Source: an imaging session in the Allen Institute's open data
# One grating, many patterns: a column of mouse visual cortex early in learning

A mouse watches the same vertical stripes flash again and again. In its primary visual cortex, one set of neurons answers for several seconds. Then, between one flash and the next, another set takes over, although the screen has not changed. Over an hour these patterns trace a complete ring. Horizontal stripes do nothing of the kind: their patterns change only slowly and never trade places.

The likely explanation is that these neurons care greatly where the light and dark bars fall on the retina, and that the mouse keeps moving its eyes sideways. The animal must find real changes on the screen against this shifting background. In this session the cortex registered nearly every real change, while the mouse, still early in training, acted mainly on changes to horizontal.

## The circuit and the task

Signals from the eye reach primary visual cortex (V1) through the thalamus, chiefly in layer 4, and pass up to layers 2 and 3. In the textbook account, "simple" cells respond to bars of one orientation in one position, and "complex" cells keep the orientation while ignoring the position. The position of a grating's bars is called its phase.

The mouse was a three-month-old female whose neurons, excitatory and inhibitory alike, made the fast calcium indicator jGCaMP8s, tethered to ribosomes to keep it in the cell body. Two-photon imaging followed 2,762 cells in eight planes, 36 to 323 µm deep, under one 400 µm square of V1. The planes probably span layer 1 to the top of layer 5, though layers are inferred only from depth and appearance. Responses are given as percentage changes in fluorescence, relative to the preceding grey.

Gratings appeared for 250 ms, separated by 500 ms of grey, 4,800 times. A grating repeated until it was replaced by one at right angles, and a prompt lick then earned water. This is the training stage that precedes natural images. The four gratings were rotated in steps of 90°. By the usual convention two are vertical and two horizontal, and the cells treated each pair as a grating and its reverse, with light and dark bars exchanged. The mouse ran 92% of the time.

Overall, 59% of cells were driven, meaning that they rose reliably by more than 5% to at least one grating. The share grew from 23% at 82 µm to 91% at 282 µm, in the same direction as the gradient reported by O'Herron and colleagues (eNeuro, 2020). Each plane was imaged every 105 ms, so finer timings rest on pooling many flashes and are good to about 25 ms.

## 1. Reversing a grating recruits different cells

The two horizontal gratings shared an orientation but few cells: of those driven by either, about a fifth were driven by both. Their average patterns of response across the population correlated at −0.03. Separate averages for the same grating correlated at 0.97 or more, and even gratings at right angles correlated at 0.10 to 0.17. Among 382 cells strongly driven by a horizontal grating, the median response to its reverse was a tenth of the best response. A third of them fell below their level in grey.

The strongly driven cells therefore behaved mostly like simple cells. The probable mechanism is the classical one: each cell has separate zones excited by light and by dark, and a grating that fits those zones becomes the worst possible fit when reversed.

The patterns were not fixed. Each horizontal grating's pattern correlated at only about 0.6 between the first and last quarters of the hour, even at similar running speeds, and the deepest planes changed most. Arousal or a slow shift of gaze could be responsible. The two patterns nevertheless stayed unrelated in every quarter.

Phase preference had a loose geography. The share of phase-selective cells preferring one of the two horizontal gratings rose from 35% on one side of the field to 70% on the other. Cells in different planes shared a preference 54% of the time when within 50 µm sideways of each other, and 46% of the time when over 300 µm apart; chance was 51%. Orientation preference showed no such dependence on distance. The map of visual space could produce this gradient, since opposite sides of the field look at different parts of a wide stripe.

## 2. Vertical gratings wander around a ring

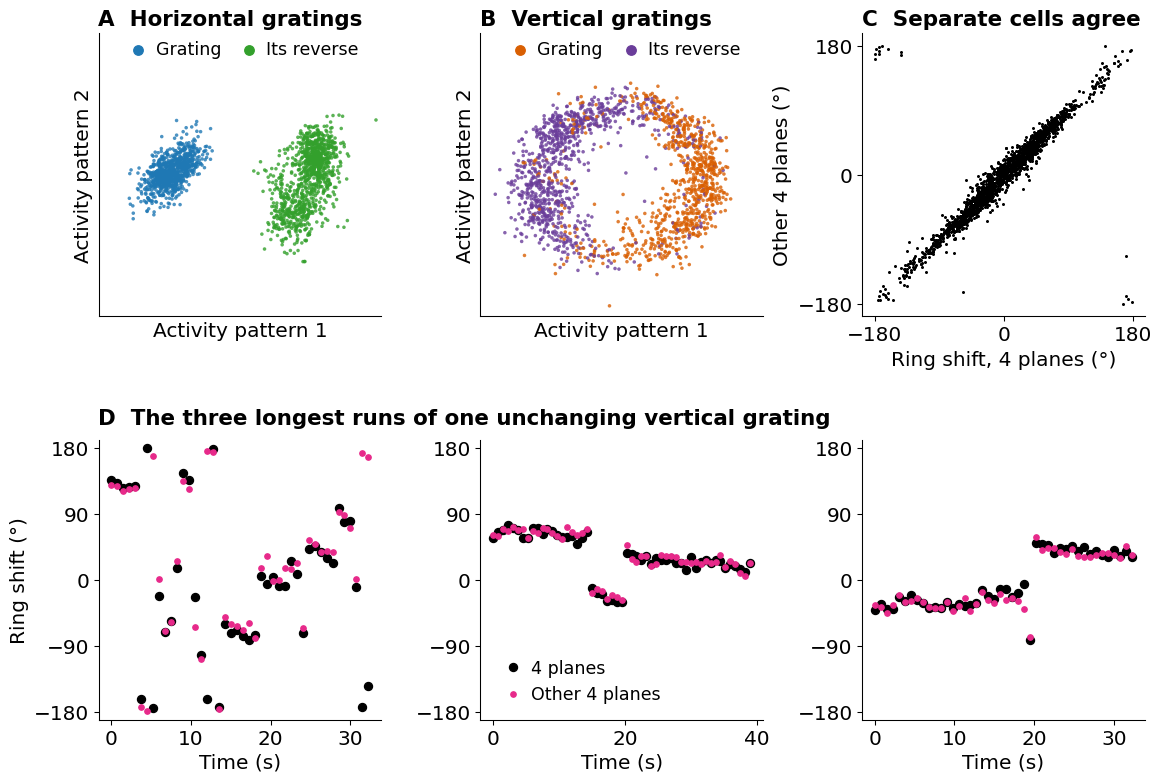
In panels A and B each dot is one flash, placed according to the two strongest patterns in the cells' responses to its appearance and disappearance. The horizontal gratings form two separate clouds, and none of 1,916 flashes crossed to the wrong side. The vertical gratings form a hollow ring. Each has a home side, but 12% of 1,789 flashes landed more than a quarter turn from home, in the territory of the reverse grating.

The whole column moved together. Two separate sets of planes, with no cells in common, agreed on each flash's position to a median of 6°, against 58° for mismatched flashes (panel C). Movement came as pauses and jumps (panel D). The median step between flashes was only 6°, but 13% of steps exceeded 45°. That is about one jump every six seconds, with a median size of 95°.

Part of what looked like unreliability in single cells was this shared movement. Among 656 cells strongly driven by vertical gratings, knowing which of the two was on the screen explained 4% of the variation between flashes. Knowing the ring position, taken from other planes, explained 16%. The wandering also made the cells look more like complex cells than they were. Average patterns for the two vertical gratings correlated at 0.51, but at only 0.12 on flashes that stayed near home.

Sideways eye movements would explain all this. They carry vertical bars across a cell's receptive field, but merely slide horizontal bars along their own length. Because stripes repeat, a steady shift eventually restores the starting pattern, which makes a ring. Head-fixed mice are known to make rapid, mainly horizontal eye movements (Meyer and colleagues, Current Biology, 2020; Zahler and colleagues, eLife, 2021). If the stripes had the 25° period published for this task, the median jump would correspond to a gaze shift of at least 6–7°.

No eye record was available, so this remains an inference. The rivals fit poorly, however. Movement of the brain should disturb horizontal responses too. Slow drift cannot produce jumps and returns within seconds, and the wandering was present in every quarter of the hour. An unlogged shift on the screen would not depend on the mouse, yet jumps occurred on 26% of flashes in the slowest quarter of running and 7% in the fastest.

## 3. A thin sheet of fast cells marks both ends of the flash

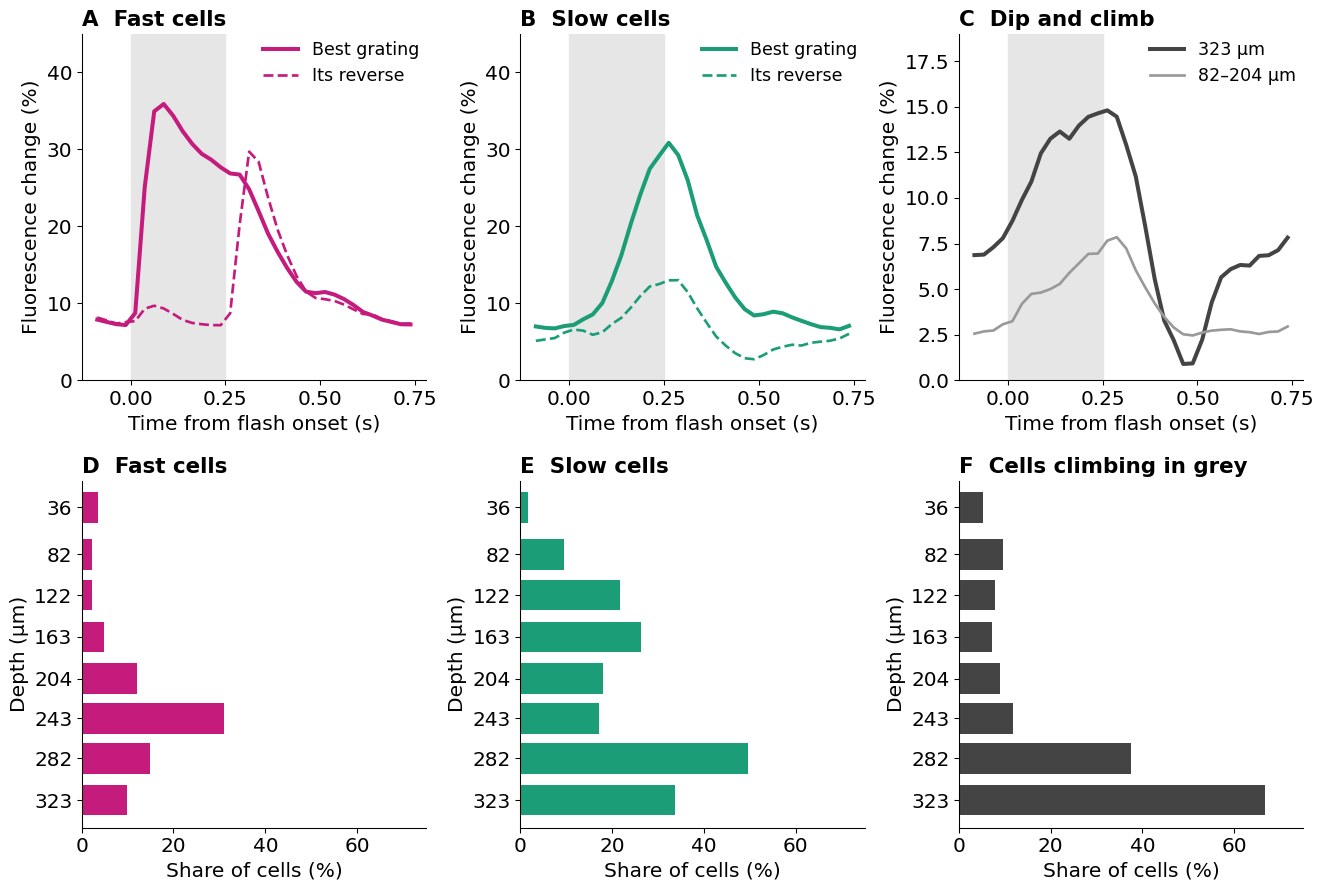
Shading marks the flash. A group of 335 cells, 12% of the total, responded abruptly when one grating appeared and again when its reverse disappeared (panel A). They reached half their peak within about 50 ms. The two events are alike from the cell's point of view: a patch of screen brightens both when a light bar arrives and when a dark bar gives way to grey. These fast cells seem to report the direction of a local change in light, but mainly for their own orientation: gratings at right angles evoked about an eighth of their best response.

They were concentrated at one depth (panel D). They made up 31% of cells at 243 µm, but 12% in the plane above, 15% in the plane below and only 2% at 122 µm. The planes at 122 and 243 µm were scanned simultaneously, so scan timing cannot explain the contrast. Removing all the surrounding glow from neighbouring tissue, the neuropil, left the peak at 30%.

A larger group of 724 slow cells built up throughout the flash and reached half their peak about 120 ms later (panel B). They peaked as the grating ended and gave no sharp response to the disappearance of its reverse. They formed half of the population at 282 µm, only 40 µm below the fast sheet, and about a quarter at 163 µm (panel E).

A reasonable guess is that the fast cells lie near the top of layer 4 and follow transient thalamic input closely, while the slow cells depend on sustained input or on excitation that builds within cortex. The abundance of slow cells beneath the fast ones shows that timing does not simply lengthen from deep to superficial.

## 4. The deepest cells dip after each flash, then climb

At 323 µm cell bodies were sparser and larger than just above, about 15 µm across against 13 µm, as expected on entering layer 5. Here the grey interval was far from quiet. Activity fell to a trough about 210 ms after the grating vanished and then rose again before the next one (panel C). Two thirds of cells there, 67%, climbed by more than 5% during grey following at least one of the gratings. Only 8% did so between 82 and 204 µm (panel F). With all neuropil removed, the deep share was still 56%.

Suppression by the grating itself was also commonest here. It affected 21% of cells at 323 µm, against 3% in the upper planes. Of 192 suppressed cells in the column, 125 were driven by another grating, and in 67 of those the best grating was the reverse of the most suppressive one. Part of the fall is the ending of activity that the previous flash had raised during grey. The pairing still suggests push and pull, in which the preferred arrangement of light and dark excites a cell and the opposite arrangement inhibits it or withdraws its drive.

Is the climb anticipation? VIP interneurons ramp up between familiar images in this task, whereas layer 2/3 excitatory cells rarely do (Garrett and colleagues, eLife, 2020). These deep climbers are far too numerous to be mainly VIP cells. The mouse did follow the rhythm, slowing by about 3 cm/s with each flash while it was working. But the climb persisted at about 60% of its size when she stood still, and it remained after she had stopped responding to changes. It also halved after a missed change, although the next flash was due at the usual time. Recovery from a wave of inhibition, stronger after a new grating, is the simpler explanation. No flashes were omitted, so anticipation cannot be excluded.

## 5. Change stands out more toward the surface

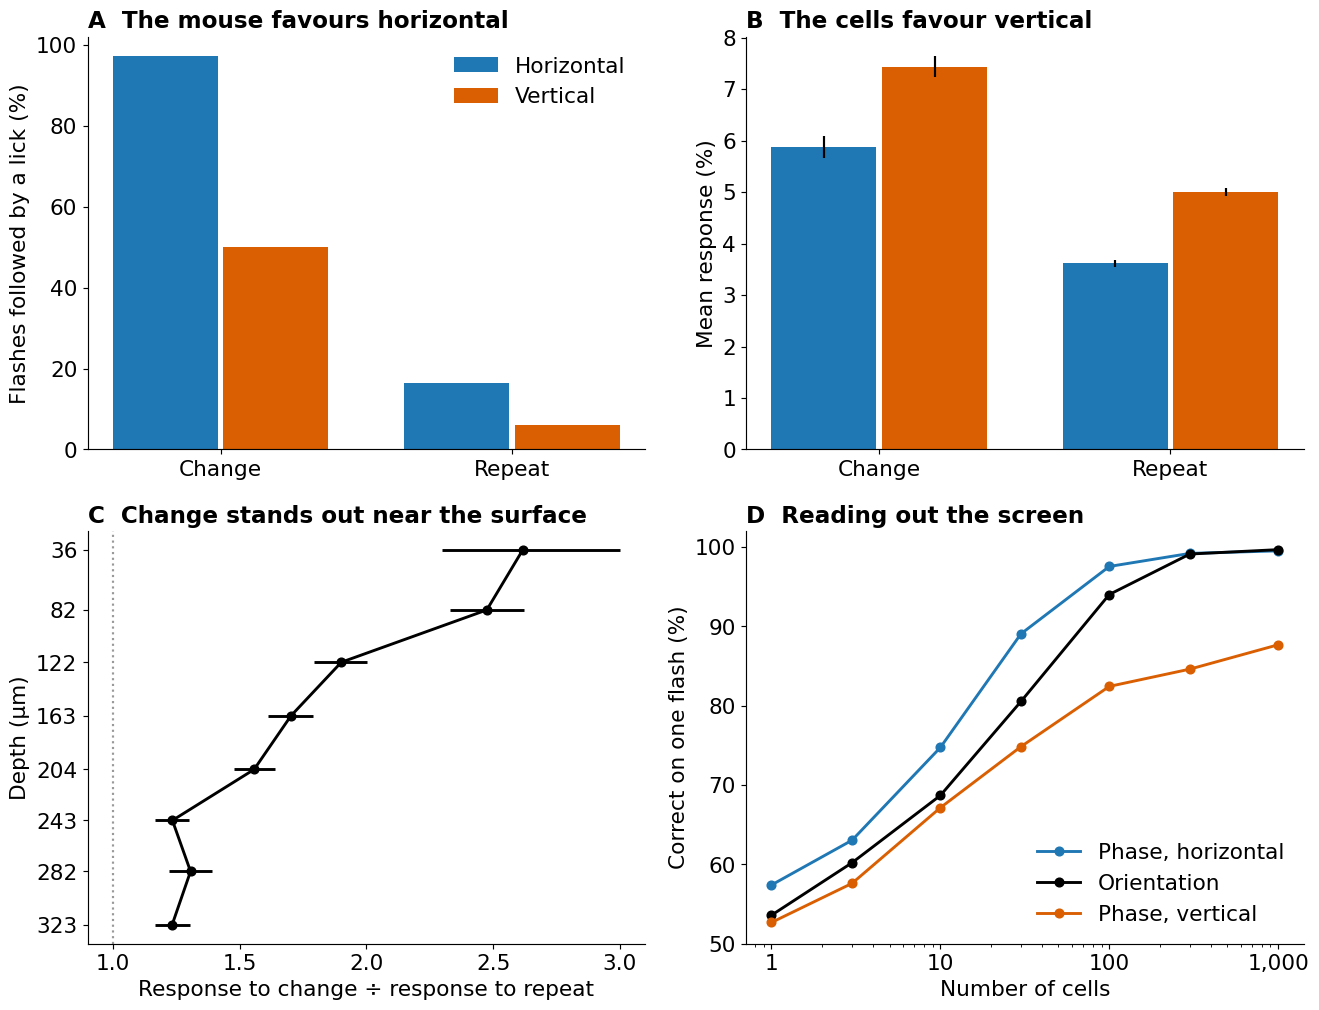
The first flash of a new orientation evoked 1.47 times the response to later repeats of the same grating. This advantage was strongly graded with depth (panel C). It was only 1.2 to 1.3 in the three deepest planes, then 1.6 at 204 µm, 1.7 at 163 µm, 1.9 at 122 µm and about 2.5 at 82 µm. The value at 36 µm rests on very weak responses. Reward was not required: on missed changes the ratio was still 1.65 in the upper planes, between 82 and 204 µm, against 1.21 at 243 µm.

The deep cells thus mostly report what is present, and the upper cells give more weight to what is new. Adaptation that accumulates across successive synapses is the likely cause, although feedback arriving near the surface could contribute.

The ring offers a natural test of what counts as new. A jump brings in different cells without changing orientation. In the upper planes, compared with repeats at the same running speed, a flash following a jump evoked about 1.3 times the usual response, whereas a real change to vertical evoked 1.8 times. A jump thus gave a third of the extra response, or two thirds if activity already raised in the preceding grey is counted. The mouse showed no sign of noticing. She licked after 5 of 85 jumps (6%), and after 40 of 603 other vertical repeats (7%).

Fresh phase therefore reproduced only part of the change response. Some adaptation may belong to the cells just used, and some may be shared among cells of similar orientation, perhaps through inhibition that pools across phases. A signal accompanying eye movements could also alter the response.

## 6. The mouse favours horizontal, but these cells do not

Judging by her licking, the mouse worked from about the sixth to the forty-third minute, and caught only 8 of 124 changes outside that period. While working, she caught 70 of 72 changes to horizontal but only 36 of 72 changes to vertical (panel A). She also licked wrongly at about one in six horizontal repeats and one in fifteen vertical repeats. She seems to have mixed the intended rule, lick at a change, with a simpler one, lick at horizontal.

The population leaned the other way (panel B). Changes to vertical evoked a mean response of 7.5%, and changes to horizontal 5.9%. Even the vertical changes she missed evoked 7.2%. Only the sparse plane at 36 µm clearly favoured horizontal changes, and its weak signal could come from surrounding fibres.

The information she needed was plentiful (panel D). On single flashes not used for fitting, a weighted sum of 30 randomly chosen cells identified orientation 81% of the time. One hundred cells reached 94%, and 300 reached 99%. One hundred cells distinguished the two horizontal phases 98% of the time. Vertical phase stayed below 90% even with 1,000 cells, as expected when all cells share the same displacement. The orientation read from the whole population switched at 280 of the session's 281 changes, including all 36 vertical changes she missed while working, and at only 17 of about 4,500 repeats.

Cortical activity was not wholly unrelated to her choice. Vertical changes she caught evoked 1.65 times the response to nearby repeats, against 1.37 for those she missed, a modest difference (p = 0.03). She was already braking during that response, so it may reflect the decision as much as cause it. The main limit on performance probably lies in how other circuits use V1's signal. One untested guess is that horizontal stripes were easier to associate with water because their cortical patterns do not jump.

## 7. After a reward, the slow response almost disappears

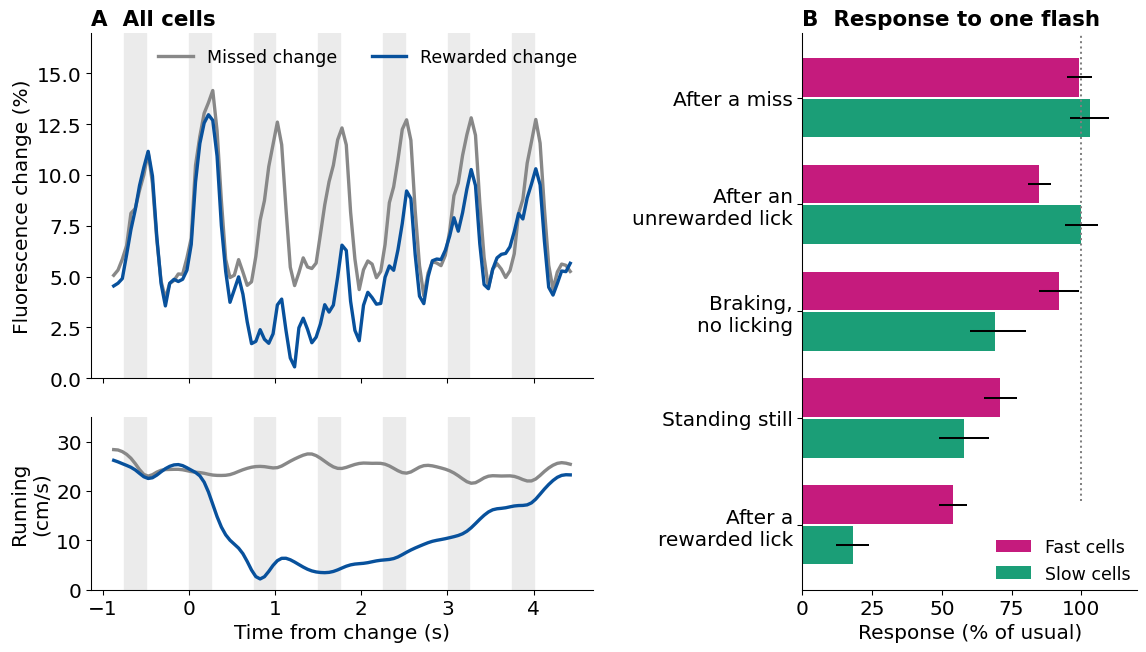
Successful licks came about half a second after the change. On the next flash, the usual population response was gone (panel A). In that period 36% of cells were less active than after a miss, and only 1.3% were more active. The loss was also present in uncorrected fluorescence.

Sustained activity suffered most. Panel B compares the onset response of fast cells with the late response of slow cells. Slow cells kept 18% of their usual response, and recovered to about 85% by the third flash. Fast cells kept 54% of their onset response, but late in the flash they too were down to about 30%. Their brief response to a grating's disappearance kept over 80% of its size, and the population still distinguished the two orientations. Visual input was therefore still arriving.

Running is known to amplify V1 responses, and the mouse stopped to drink, but stopping accounts for only part of the loss. Slow cells kept 58% of their response when she stood still without licking, and 69% when she braked to a similar speed without licking. After an unrewarded lick they usually responded normally, but kept only half on the 28 occasions when she also nearly stopped.

The start of drinking may briefly withdraw the cortical amplification on which sustained responses depend, leaving more of the direct input intact. This is a guess. Partial closing of the eye could contribute, and reward cannot be separated from vigorous licking. Free rewards, though few and variable, point the same way: slow cells kept about a third of their response after the eight she drank promptly, and nearly 90% after the other five.

## What this column shows

These results come from one hour in one mouse. They cannot show what learning changed, and they do not separate excitatory from inhibitory cells. Within those limits, the column has a clear division of labour. Cells concentrated in a narrow sheet report the arrival and departure of bars quickly. Slower cells add a response that depends heavily on what the animal is doing, and the upper layers emphasise a new orientation. The identity of the active cells shifts every few seconds under vertical stripes, probably with gaze, yet orientation and change remain easy to read. At this stage of training, the cortex carried a better answer than the mouse gave.

